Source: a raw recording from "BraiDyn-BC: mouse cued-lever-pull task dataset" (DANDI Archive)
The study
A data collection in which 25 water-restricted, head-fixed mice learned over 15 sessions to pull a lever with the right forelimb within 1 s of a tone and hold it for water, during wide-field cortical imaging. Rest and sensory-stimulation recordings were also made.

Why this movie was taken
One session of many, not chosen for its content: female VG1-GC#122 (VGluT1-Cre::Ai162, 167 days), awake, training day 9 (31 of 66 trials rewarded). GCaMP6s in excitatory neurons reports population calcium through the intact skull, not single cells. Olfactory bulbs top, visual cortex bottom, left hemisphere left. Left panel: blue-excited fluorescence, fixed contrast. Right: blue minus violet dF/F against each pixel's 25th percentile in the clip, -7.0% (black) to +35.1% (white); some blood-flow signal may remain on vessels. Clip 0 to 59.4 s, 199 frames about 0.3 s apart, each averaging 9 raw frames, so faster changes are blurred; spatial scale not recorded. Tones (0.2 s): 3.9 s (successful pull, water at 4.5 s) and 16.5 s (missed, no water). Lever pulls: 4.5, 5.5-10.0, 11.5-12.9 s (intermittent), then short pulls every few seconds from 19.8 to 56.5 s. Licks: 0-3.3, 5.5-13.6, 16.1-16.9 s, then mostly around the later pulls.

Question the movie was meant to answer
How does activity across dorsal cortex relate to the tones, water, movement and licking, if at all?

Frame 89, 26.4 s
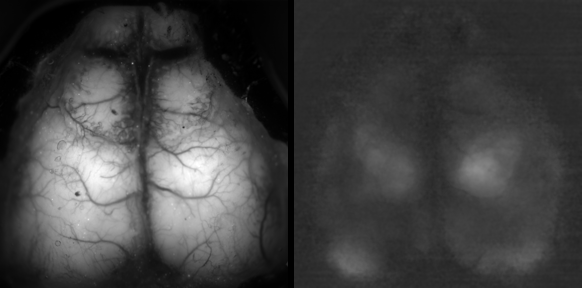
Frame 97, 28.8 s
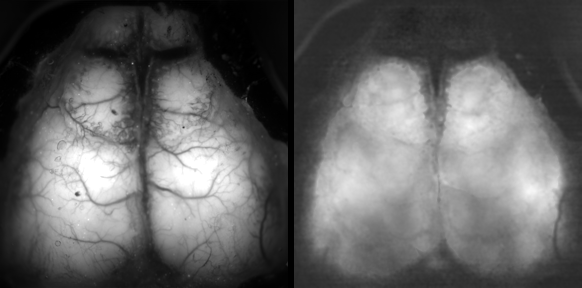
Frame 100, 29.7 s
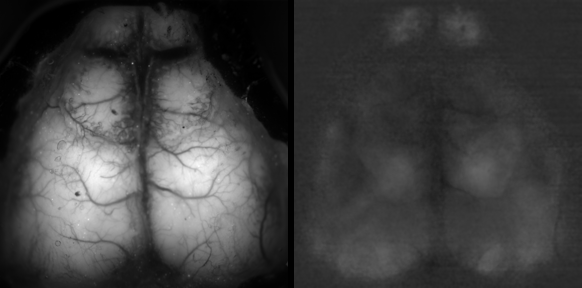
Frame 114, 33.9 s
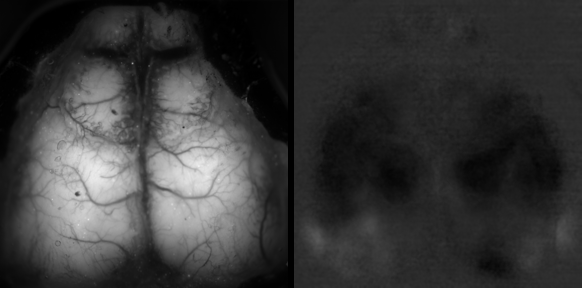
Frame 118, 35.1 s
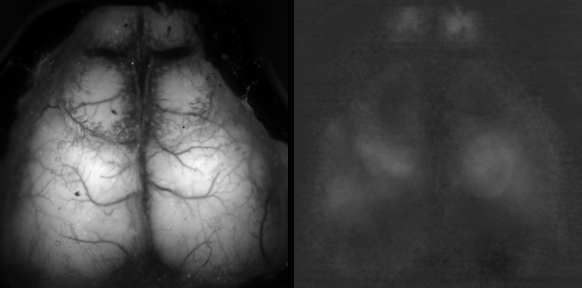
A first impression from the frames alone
From 25.5 s, brief cortex-wide calcium bursts of 20-35% recur, usually at pull onset, after 25 s in which similar actions produced none this large. Frames: longer pulls and licking before 14 s come mainly with limb patches and a weak frontal arc. From 25.5 s (for example 28.8, 45.6, 51.0, 58.2 s) excitatory neurons of both hemispheres rise within one or two samples and then fall below baseline. Nine of the last 13 pulls carry a strong burst, and several bursts build up before the pull. Established: large synchronous events occur in some GCaMP6 lines but were rare with this Cre driver and untested with this reporter (PMC5604087). Inference: this could be a change of state (disengaged, self-paced pulling), a motor command with arousal, or abnormal synchrony that itself triggers or coincides with a pull. The change in coupling between the same action and the cortex within one minute is the unusual part.

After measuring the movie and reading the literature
One mouse shows brief, large cortex-wide calcium bursts
In three one-minute clips from one mouse, but almost never in single clips from three other mice of the same genotype, most of the cortex lights up for about a second or less every few seconds, often as the mouse pulls a lever; this resembles abnormal synchrony known in some calcium-sensor mice, but whether it is abnormal is untested.

The decisive tests could not be run: field potentials, 30 Hz traces, and face or pupil video. What follows is therefore a description of bursts, with their cause left open.

The bursts are real in the pixels. Eleven times in the main clip both hemispheres brighten together, by 11-19% on average, and decay within about a second. The blue channel shows them and the implied violet channel barely moves. Averaging nine raw frames can lower and widen a burst but could not create it; it does blur whether cortex or pull comes first. Pixelwise baselines and clipping affect depth of the dips. One-minute excerpts limit every comparison between mice and sessions, and a full session could change the counts.

The best-supported claim is about one animal. Mouse #122 has 29 tall, narrow bursts in 3 of 3 clips; single clips from three other mice contain 1 such peak in total. This survives changes of narrow-width threshold and scaling to each clip's variability, but weakens if width is ignored, because the other mice also have tall, broad responses. At short isolated pulls, #122 bursts in 17 of 33 and the others in 0 of 22, of which one mouse gives only one pull. Across days the coupling varies: 9 of 13, 6 of 10 and 2 of 10.

The first reader's change at about 25 s is partly right. Short pulls carried bursts in 0 of 3 cases before and 9 of 10 after (p = 0.014, split chosen after viewing). But a burst of similar size occurred at 15.3 s without pull or lick, and burst rate outside long licking did not clearly differ (p = 0.12). Long licking may explain part of it: none of 29 bursts fell inside long bouts, about 8 expected. That result is pooled; single sessions are mostly not significant, and 2-3 bursts fall just before or at the start of a bout.

Interictal-like synchrony (about 45%) and a strong normal movement or arousal burst (about 42%) are nearly tied. Size, rate, symmetry and animal specificity favour the first. Pull coupling, varied maps and a positive movement correlation on day 13 favour the second; 9 of 29 bursts without a pull, and no such correlation in the other two sessions, count against it.

The nearest opened paper, PMC5604087, describes such events in other GCaMP6 lines with electrophysiology. The source reports that its animals showed none, in a supplementary figure I could not see. New here is only a candidate animal worth checking, with full-rate data from all 25 mice on one prominence-width plot.

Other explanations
1. Strong but normal movement-initiation or arousal burst in this animal (about 42%). For: pull coupling; varied area maps; rise before some pulls; movement correlates with peak activity on day 13 (rho 0.49, p = 0.007). Against: 9 of 29 bursts without a pull (two of these with licks), one near stillness; movement correlation absent in the main clip (-0.30, p = 0.11) and negative on day 3 (-0.61). Unrecorded whisking or face movement remains possible.
2. A real change of state around 25 s (about 10%). For: burst at 0 of 3 early and 9 of 10 late short pulls (p = 0.014). Against: three early pulls; burst rate not clearly different (p = 0.12); 15.3 s burst; on day 3 bursts appear at 3 of 6 early and 3 of 4 late pulls. It could act together with either cause.
3. Abnormal synchrony that triggers the pull (sub-form of the best explanation): order not resolved; mice without bursts also pull every few seconds.
4. Blood flow, motion, subtraction or display artefact (under 3%): blue carries it, violet does not.
5. Sensor gain alone: IQR scaling keeps the contrast.

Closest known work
PMC5604087 (opened) is nearest: large, brief, bilateral epileptiform events in GCaMP6 lines, >0.1 Hz and >10% dF/F, found by the prominence-width plot used here. Differs: it has field potentials, its Table 2 has no Ai162, Slc17a7-Cre was affected in 1 of 5 mice with Ai93 and 0 of 7 with Ai95, and it reports no obvious behavioural signs apart from rare seizures. Left as new: a similar-looking burst class in one VGluT1-Cre::Ai162 mouse, often at pulls and not found inside long lick bouts.
PMC9671502 (opened, keyword passages): activity before self-initiated lever pulls in Ai93/Ai94 mice; averages and decoding, no narrow burst class in the passages read.
PMC12307678 (opened): source.
PMC13738511 (abstract only): resting rotational modes predict cued pulls; not bursts.
PMC6086366 (Daigle 2018 as I recall it; not in the open collection): Ai162 findings unchecked.

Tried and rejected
'None this large' before 25.5 s: rejected. Abrupt change of coupling: not rejected, weakly supported. Artefact and gain alone: rejected. Movement size as sole driver: not supported in two sessions, positive in day 13 (2 s bins). Limb-cortex sparing in off-pull bursts: not significant (ratio 0.76 vs 1.07, p = 0.08). Strict statement that bursts are absent around drinking: narrowed, since they occur at bout starts. Lag and true width: not resolvable. A check failed and was rerun as a check. Searches found nothing closer.

